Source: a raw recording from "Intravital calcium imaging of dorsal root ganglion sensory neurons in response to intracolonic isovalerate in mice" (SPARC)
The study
The authors image sensory neurons in the intact L6 dorsal root ganglion of living, isoflurane-anaesthetised NaV1.8-GCaMP6s mice (males and females, 10-30 weeks old). The ganglion is exposed by laminectomy, the spine is held in a stereotactic frame, and isovalerate (200 μM) is given through a rectal catheter. A separate group gets alosetron, a 5-HT3 receptor antagonist, 10 min before isovalerate, to test for serotonergic signalling.

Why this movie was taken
It is one of many recordings, one or more per mouse, collected to compare activity at baseline and after the enema, between sexes and with or without alosetron. This mouse is in the isovalerate group without alosetron. Grey is GCaMP6s in NaV1.8 neurons (brighter when calcium rises). Confocal, single panel, 1.66 µm per pixel, 414 frames from 0 to about 419 s, about 1 frame per second. Lightly smoothed, gamma 0.7, one contrast for the whole movie; movement is not corrected. Enema time and the protocol step covered are not recorded, so the file may or may not include the stimulus. The recording was not chosen for its content and may be uneventful.

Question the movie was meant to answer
Does the activity of L6 sensory neurons change with intracolonic isovalerate, and if so in which cells and when?

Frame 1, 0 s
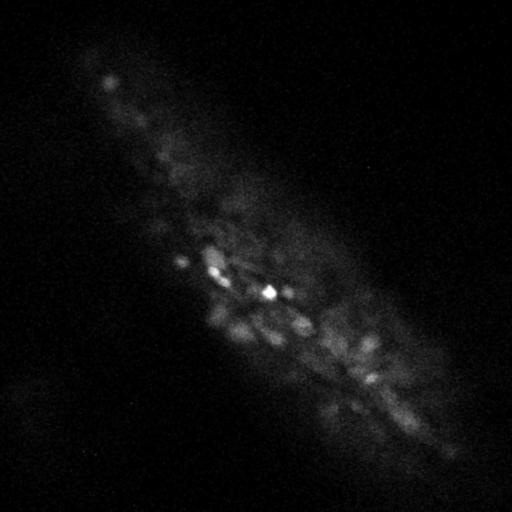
The L6 dorsal root ganglion houses the cell bodies of pseudounipolar sensory neurons, each with one axon branch to the periphery and one to the spinal cord. In this ganglion NaV1.8, and so GCaMP6s, marks mostly nociceptors and other small-diameter afferents. Only a minority of L6 neurons supply the colon, via the pelvic nerve; the rest serve skin, muscle and other pelvic organs. From other work, isovalerate activates enterochromaffin cells in the gut lining, which release serotonin onto 5-HT3 receptors on nearby afferent endings. Spikes travelling from there can invade the soma and open calcium channels, so GCaMP6s brightens within about a second and fades over seconds. The experiment asks whether isovalerate recruits such cells.

At the start, most labelled neurons look to be at low calcium: rounded somata along one flank of the elongated ganglion glow modestly over a diffuse haze, probably from out-of-focus cells and fibres. One small mid-ganglion soma is far brighter, and a compact pair beside a larger, dimmer neuron is also raised. These may be firing spontaneously, but strong reporter expression or calcium overload in a surgically stressed cell would look the same in one frame. Only their later time course can separate these, and nothing yet ties them to the colon.

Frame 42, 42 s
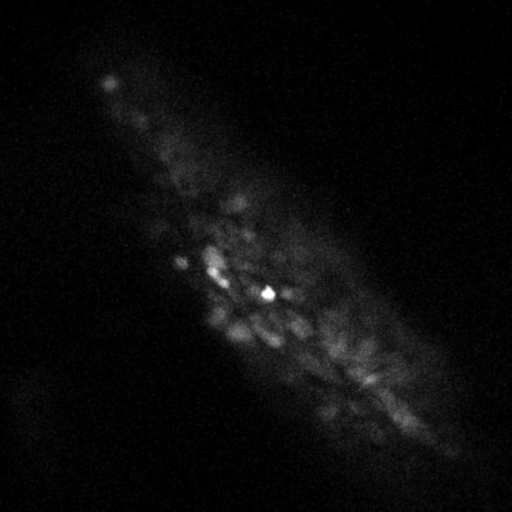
Individual neurons fire briefly and separately while most of the ganglion stays at low calcium. By 7 s, a small soma just beyond the brightest cell and another in the cluster farther along the ganglion have brightened. The first has lost half its rise by 17 s and sinks into the haze over the next few seconds; the second is already dim by 10-14 s. A mid-ganglion neuron then roughly doubles its signal from 17 s and is back down by about 30 s. These fit spike bursts followed by calcium pumping and buffering. A rounded soma in the far cluster, already bright at 0 s, holds for about 30 s and then fades, so its firing probably began before the recording and stopped here. By 42 s two previously faint somata higher in the ganglion have started to rise, one from about 37 s and the other at 41 s.

The brightest soma and the compact pair stay high, which makes a single burst unlikely and favours strong expression, calcium overload or tonic firing; clipping could hide changes in the brightest cell. Several lower neurons alternate between sharper and dimmer together, probably because breathing shifts the focus, so I do not count these as activity. Such sparse, unsynchronised events look like ongoing activity, and nothing links them to isovalerate.

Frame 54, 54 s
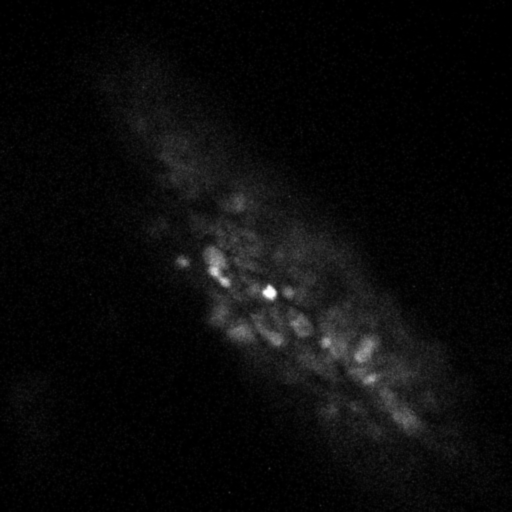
Two neighbouring sites in the cluster farther along the ganglion now raise their calcium. An oval signal is absent at 48 s, clear by 50 s and still high at 54 s while its surroundings hardly change, so focus drift is unlikely. It covers the rounded soma that was bright at the start plus a spot just beside it toward the lower edge, so it is probably two adjacent neurons, an inner and an outer one, rising together. A rise within 2 s fits a spike burst opening voltage-gated calcium channels, and the plateau suggests that firing continues or that calcium is cleared slowly. A smaller soma nearby stands out at 54 s after a fainter rise around 46 s, perhaps repeated short bursts.

Of the two upper somata, the larger one that rose at 41 s stays about twice its resting signal to 54 s, a sustained transient, while the smaller one fades by about 50 s. Farther up, a bright soma at the ganglion's end vanishes between 42 and 46 s together with the haze around it; the tissue there has probably slipped out of focus, so this is not read as a loss of calcium.

The brightest soma and the compact pair remain high. Recruitment is still sparse and staggered, and an isovalerate response cannot be told from spontaneous firing.

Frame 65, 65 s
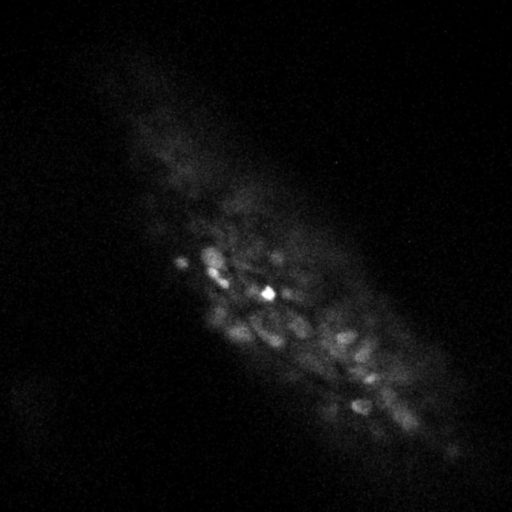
Several neurons raise calcium one after another within about 5 s. The soma above the brightest cell starts at about 59 s; its rise is as large as the one at 7 s, so it is the same cell bursting again. A faint soma at the far tip of the ganglion follows at 61 s. Two more in the far cluster rise at 63-64 s, one beside the oval pair and the other near the lower edge; both are faint or hidden at 63 s and clear at 65 s while nearby cells hold steady, which favours spike-driven calcium entry over a focus shift. The lower cell has a bright rim and dimmer centre, as expected if GCaMP6s is largely excluded from the nucleus. Such a close sequence could mean a shared input, but with so few cells chance remains plausible.

The oval pair stays high until about 60 s and has lost much of its rise by 65 s, which fits bursts that have ended or slowed, followed by clearance, rather than steady firing. Their smaller neighbour has fallen back by about 57 s and the larger upper soma by about 60 s.

Different cells are taking turns, but without an enema time this remains compatible with spontaneous activity.

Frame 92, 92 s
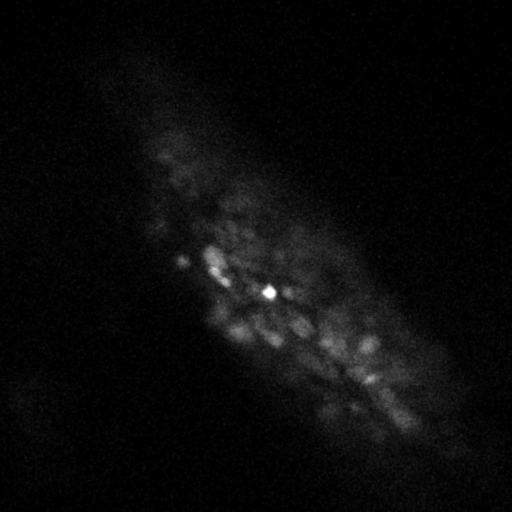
Activity in the ganglion keeps passing from cell to cell, as earlier transients end and new ones begin separately. The two far-cluster cells that rose together at 65 s part ways: the one beside the oval pair is back in the haze by 69 s, while the lower cell stays bright at 69 s, has lost half its rise by about 73 s and is near baseline by 83 s. The lower cell probably fired a longer burst or clears calcium more slowly, and the mismatch weakens the shared-input idea.

A mid-ganglion neuron then brightens from 77 s, peaks at 82 s and has fallen back by about 90 s while its neighbours barely change, which fits a modest burst of its own. At the oval site calcium had sunk by 74-83 s; from 87 s only the inner, rounded soma rises again, within about 2 s, while its outer neighbour stays at rest. The pair can therefore fire independently, and their joint rise near 50 s was not one cell or a fixed coupling. The soma above the brightest cell loses half its rise by 74 s and fades into the haze by about 80 s. At 92 s a small soma beside the compact pair is just starting to rise.

This turnover still gives no sign of coordinated recruitment by isovalerate.

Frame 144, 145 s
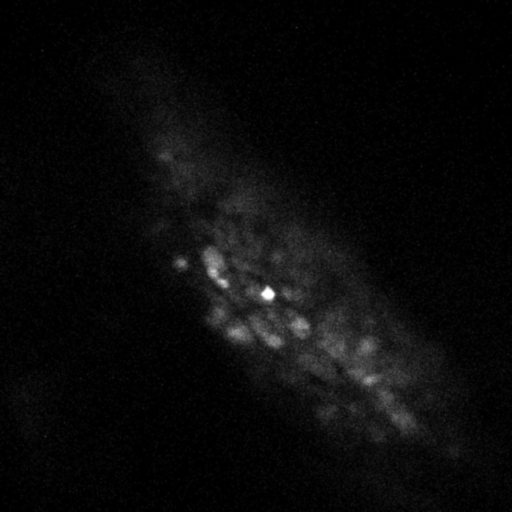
The ganglion continues its staggered firing, but one neuron departs from the brief-burst pattern: the inner soma of the oval pair, raised at 87 s, holds a plateau for about a minute and falls only near 149 s. A plateau far longer than the decay seen elsewhere needs continued firing. On top of it the outer soma fires its own transient from 114 to about 130 s, which is why the signal looks oval at 119 s and rounder before and after.

Elsewhere the events are short. A small soma beside the compact pair nearly triples its signal at 94 s and is down within about 6 s. Small somata near the lower edge at 110 s and just below the brightest cell at 138 s are similarly brief, while a faint far-flank cell stays up from 119 to 133 s. A neuron higher in the ganglion is raised from 125 to 138 s, the same site that rose at 41 s. The soma above the brightest cell rises at 114 s and again at 128 s, and the far tip at 99 and 133 s, so both fire recurrent bursts. At 145 s the mid-ganglion neuron has brightened again.

Several cells are active repeatedly and on their own schedules, which fits ongoing discharge; no coordinated isovalerate response is evident.

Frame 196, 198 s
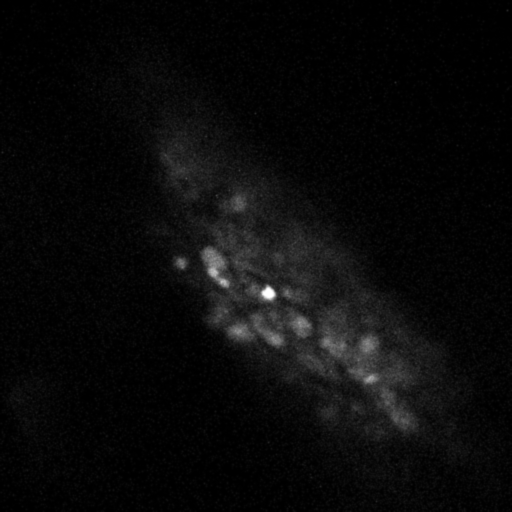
The ganglion keeps up its sparse discharge, now with two clusters of near-simultaneous events. The mid-ganglion neuron that brightened at 145 s is dim by 154 s, so its burst was short. Around 170-180 s a lower-edge soma rises first, at 169 s, in the same place as the cell that fired at 65 s and with the same bright rim; the outer soma of the oval pair follows at 172 s, the far-tip soma at 174 s, and the soma above the brightest cell and another far-cluster soma at 178 s. This is the widest overlap so far, yet the inner soma of the pair stays at rest and the starts are spread over about 10 s, so chance or a loose common drive both remain possible. Neighbouring tissue in the core holds steady, which argues against a focus shift there. It has largely subsided by 191 s.

A second, different group follows: the neuron higher in the ganglion and the mid-ganglion neuron rise at about 190 s, and the inner soma of the pair at 194 s while its outer neighbour is silent. At 198 s the inner and upper cells are still clearly raised and the mid-ganglion one is already falling.

Membership changes from one cluster to the next, and nothing yet marks a sustained isovalerate response.

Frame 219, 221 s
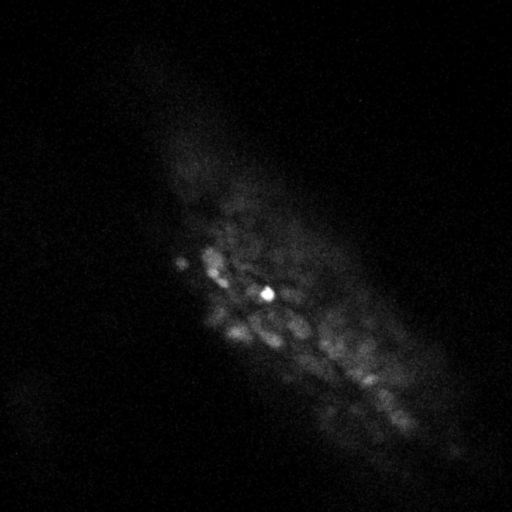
The ganglion enters a quieter spell as neurons raised at 198 s return toward rest. The neuron higher in the ganglion loses most of its rise by 202-209 s. The inner soma of the oval pair declines more slowly: it still stands out at 206 s, has lost half its rise by 210 s and is close to its surroundings by 221 s. The mid-ganglion neuron, already falling at 198 s, is down by about 203 s. Nearby somata in the core keep their brightness, which favours falling calcium over a focus shift. Firing has probably stopped or slowed, leaving pumps and mitochondria to clear the calcium; the different decay rates may reflect burst length or cell size. Toward the upper end of the ganglion, by contrast, haze and somata fade together between 180 and 220 s, so that end is probably slipping out of focus and any activity there is being lost.

Activity is not absent. The soma at the far tip is raised from 214 to 223 s, as it was at 61, 99, 133 and 174 s, a regular firer at about 38 s intervals, and a small far-cluster soma fires around 219-222 s. The brightest cell and compact pair stay high despite the lull, again favouring strong expression or sustained calcium. Recruitment is not building, so this stretch shows no sign of a sustained isovalerate response.

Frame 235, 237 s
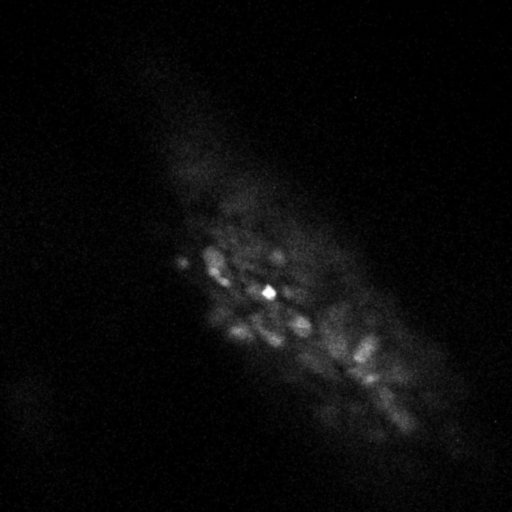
The quiet spell ends as four separate neurons raise calcium within about 3 s of each other. At the oval site the outer soma brightens first, at 233-234 s, and by 236-237 s the signal is stronger and elongated because the inner neighbour has joined. The mid-ganglion neuron and the soma above the brightest cell rise at about 234 s too, while the compact pair and most other cells barely change. Rises this fast and selective fit new spike bursts opening calcium channels better than a focus shift.

The soma above the brightest cell was also up alongside the outer soma near 62, 119 and 181 s. Repeated pairing hints at a shared intermittent drive, perhaps organ contractions. Against that, the order is not fixed: the outer soma led by about 10 s at 49-59 s, rose together with it at 114 s, led by 6 s at 172-178 s and by about 1 s now. Two cells that each fire about once a minute would also overlap often by chance. With only a few cells involved and no enema time, an isovalerate response is still not established.

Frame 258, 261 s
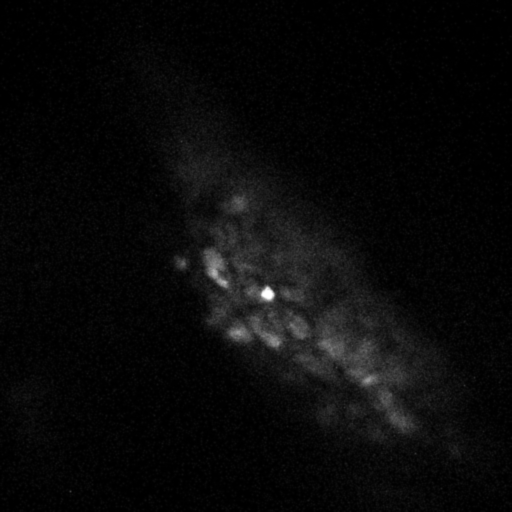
The four neurons that fired near 237 s now clear their calcium at different rates. The mid-ganglion neuron has lost half its rise by 240-241 s, leaving a dim rim around a darker centre, so its burst was brief. The soma above the brightest cell reaches half by about 248 s and is almost gone by 256 s. The oval pair is slowest, still distinct at 250 s, weak by 257 s and merged with its surroundings at 261 s; both its somata probably fired longer or clear calcium more slowly. Their shared onset could still reflect a common drive, but their responses were not equally long.

A lower mid-ganglion neuron, otherwise steady, flashes at about 248 s and is down within a few seconds, as a very short burst would be. The far-tip soma rises again from 247 s and is still raised at 261 s, about 33 s after its last event, in keeping with its own regular rhythm. From 258 s the neuron high in the ganglion is newly raised at the site active near 45, 130 and 193 s, which makes it another intermittent firer, while nearby cells barely change.

Activity returns to its earlier sparse level, with no sustained isovalerate response evident.

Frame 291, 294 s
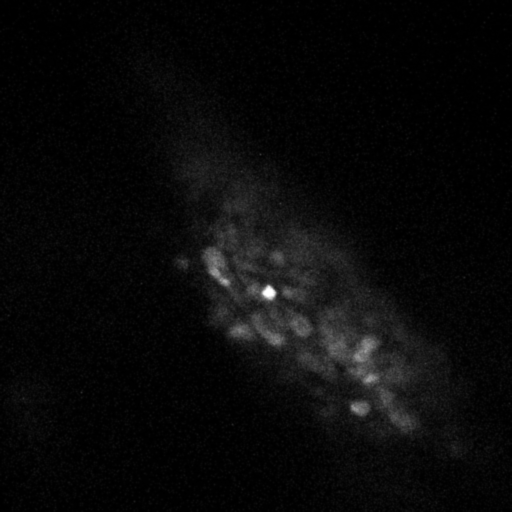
After a stretch with only small, scattered events, the soma above the brightest cell and the oval pair raise calcium again. The neuron high in the ganglion is fading at 266 s and back in the haze by 272 s. Before the next joint rise, a small soma just below it is up from about 267 to 278 s, a faint far-flank cell from 267 to 274 s, and a soma adjoining the mid-ganglion neuron around 278 s, so firing never stops altogether.

The soma above the brightest cell and the inner soma of the pair then rise together at about 284 s. The outer neighbour joins only at 293 s, making the signal elongated at 294 s; near 237 s it had led. The start of the joint rises has come at intervals of about 50-65 s, but the order within the pair and the lag of the upper soma keep changing. That argues for cells with similar rhythms of their own as much as for a shared drive; bladder or bowel contractions remain a guess.

The lower-edge soma rises at about 289 s and is strongly raised at 290-294 s while nearby cells hold steady, at the same place as the cell active at 65 and 171 s, so it is probably that neuron bursting a third time. The pattern recurs rather than building, so an isovalerate response remains unproven.

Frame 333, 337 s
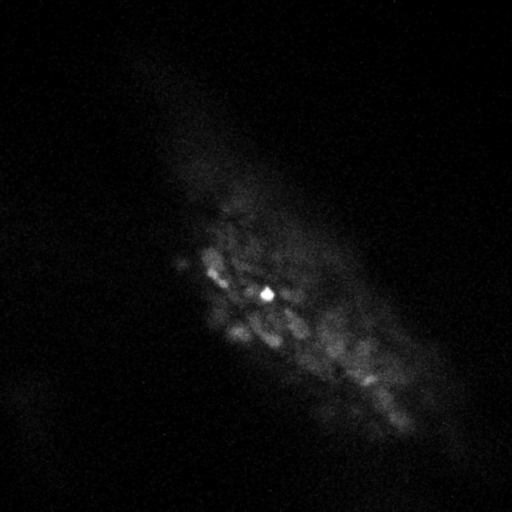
The ganglion winds down from its last joint episode, and its members fall out of step. The soma above the brightest cell has lost half its rise by 300 s and the lower-edge soma is nearly gone then too. The lower-edge cell clears over about the same 5-6 s as after 65 and 171 s, which supports one neuron firing similar bursts each time. The oval pair stays high longest. Its outer soma dips at about 306 s, rises again at 309 s and falls from 318 s, so it fires at least two bursts; the inner soma holds a plateau from 284 s until about 330 s, and both are near their surroundings by 337 s. A plateau that long needs continued firing rather than slow clearance alone, since the same cell fell within about 20 s after its shorter bursts.

The mid-ganglion neuron brightens at 306-308 s and is back down by 316 s, about 20 s after the others rose. It rose with them at 237 s, so any shared drive reaches it loosely at best. The neuron high in the ganglion is raised from 308 to about 322 s, and a soma adjoining the mid-ganglion neuron from about 328 s.

By 337 s the ganglion is nearly quiet, with only that soma still modestly raised. No sustained isovalerate response has appeared.

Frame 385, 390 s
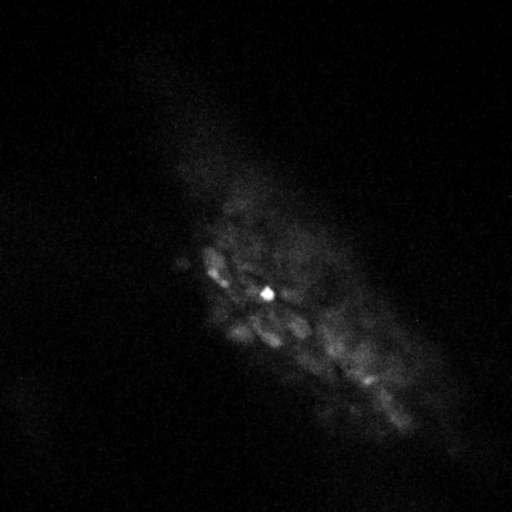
The next episode is only partly shared, and the oval pair no longer keeps step with the soma above the brightest cell. Apart from a brief event in a small far-cluster soma at 341-346 s, the ganglion is quiet until the mid-ganglion neuron rises at 348 s and the soma above the brightest cell at 351 s, while the oval site stays at rest. The mid-ganglion neuron has lost half its rise by 357 s and the upper soma by 365 s, which fits short bursts. At the oval site the outer soma then rises alone, from 363 s, holds until about 380 s and is near its surroundings by 390 s, while its inner neighbour stays silent. The neuron high in the ganglion fires a full-sized transient from 373 to 382 s, comparable with its earlier ones.

The soma above the brightest cell now leads the outer soma by about 12 s, whereas the outer soma led by about 10 s near 50-60 s. The outer soma has fired every 58-70 s and the other mostly every 50-67 s, so two separate rhythms sliding past each other explain the changing lag better than one drive reaching both. By 390 s activity is low again, with no sustained isovalerate response.

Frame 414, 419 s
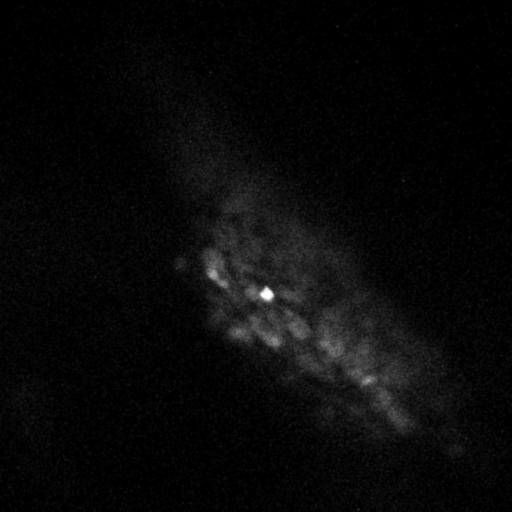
The ganglion ends with one more staggered episode. The soma above the brightest cell and the inner soma of the oval pair both rise at about 393-394 s, within a second or so of each other, and the mid-ganglion neuron follows at 398 s while its neighbours hold steady. Both of the first two have lost half their rise by about 405 s, so they fired bursts of similar length, and the mid-ganglion neuron is down by about 407 s. The signal at the oval site stays round because the outer neighbour does not join.

The upper soma fires only about 42 s after its last rise, so its rhythm is loose. It has now started together with the inner soma three times, near 235, 284 and 394 s, yet the inner soma also fired alone at 87 and 194 s. That keeps an occasional shared input possible for this one pair, without showing a common drive to the group.

From about 406 s a soma adjoining the mid-ganglion neuron is raised, and it is still modestly so at 419 s among the persistently bright cells and dim resting somata. Across the recording a few neurons fire intermittently without recruitment building. This looks like ongoing discharge, but without an enema time the movie cannot show whether isovalerate affected it.

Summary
NaV1.8 sensory neurons in the L6 ganglion carry signals from skin, muscle and pelvic organs. Spikes reaching the soma open calcium channels, so GCaMP6s brightens, then fades as calcium is cleared. Most labelled cells stayed near rest, while a small set produced brief transients that probably reflect spike bursts, many of them recurring. The oval site in the far cluster is two adjacent neurons. The outer one rose at 49, 114, 172, 233, 293 and 363 s; the inner one rose at 49, 87, 194, 235, 284 and 394 s, holding plateaus of about 60 s from 87 s and 50 s from 284 s. The soma above the brightest cell fired nine times, mostly 42–67 s apart, a neuron higher in the ganglion six times and a lower-edge soma at 64, 169 and 289 s. The far-tip soma fired about every 38 s up to 250 s. From peak, signals took about 3 s to over 10 s to fall by half. The brightest soma stayed high, though clipping hides change in it; the compact pair stayed bright but lost about half its signal. Tissue along the flank and at both ends of the ganglion faded while the core held, so those regions probably drifted out of focus.

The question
The movie does not answer it. It shows which neurons are active and when, but the enema time is unknown and the file may not include the stimulus. Activity was present from the first seconds and did not build; the same few cells kept firing throughout. This fits ongoing discharge. Basal activity is expected: a study of L4 ganglia found about 8% of neurons spontaneously active in saline-injected controls (PMC11017743), and a review of in vivo work with intracolonic isovalerate cites higher basal activity in females, with only 2.2% of female neurons responding (PMC13257258). Recurrent firing also appears in two other recordings of this dataset, one with alosetron, though their protocol steps are unknown too. A weak or intermittent isovalerate response cannot be excluded, and no cell is identified as a colon afferent. Loss of focus at the ends also hides any activity there. A marked enema time and a baseline from the same cells are needed.

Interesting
First, several neurons kept loose clocks of their own: about 63 s for the outer soma of the oval pair, 56 s for the soma above the brightest cell and 38 s for the far-tip soma. The lag between the first two changed from the outer soma leading by 10 s near 50–60 s to trailing by 12 s near 351–363 s, which fits separate rhythms better than one shared drive. Their origin, in the soma, the sensory ending or a rhythmically moving organ, is unknown. The soma above the brightest cell and the inner soma did start within about 2 s of each other three times, which is suggestive but was one of many pairs that could have matched. Blocking the nerve with lidocaine, with colonic and bladder pressure recorded, would separate these.

Second, the inner soma sometimes gave a burst of 10–16 s and sometimes a plateau of about 50–60 s, while the mid-ganglion soma always fell within seconds. Because one cell did both, firing duration must vary; calcium clearance may also differ between cells. Fixed-length nerve stimulation would measure clearance alone.

Third, an isolated soma at the ganglion's flank, bright at 0 and 65 s, is much dimmer by 294 and 419 s, and one at the upper end vanished between 42 and 46 s. Since the surrounding haze faded with both while the ganglion's core did not, loss of focus is the likelier cause, and general bleaching is unlikely. A calcium-insensitive red reporter would settle it.

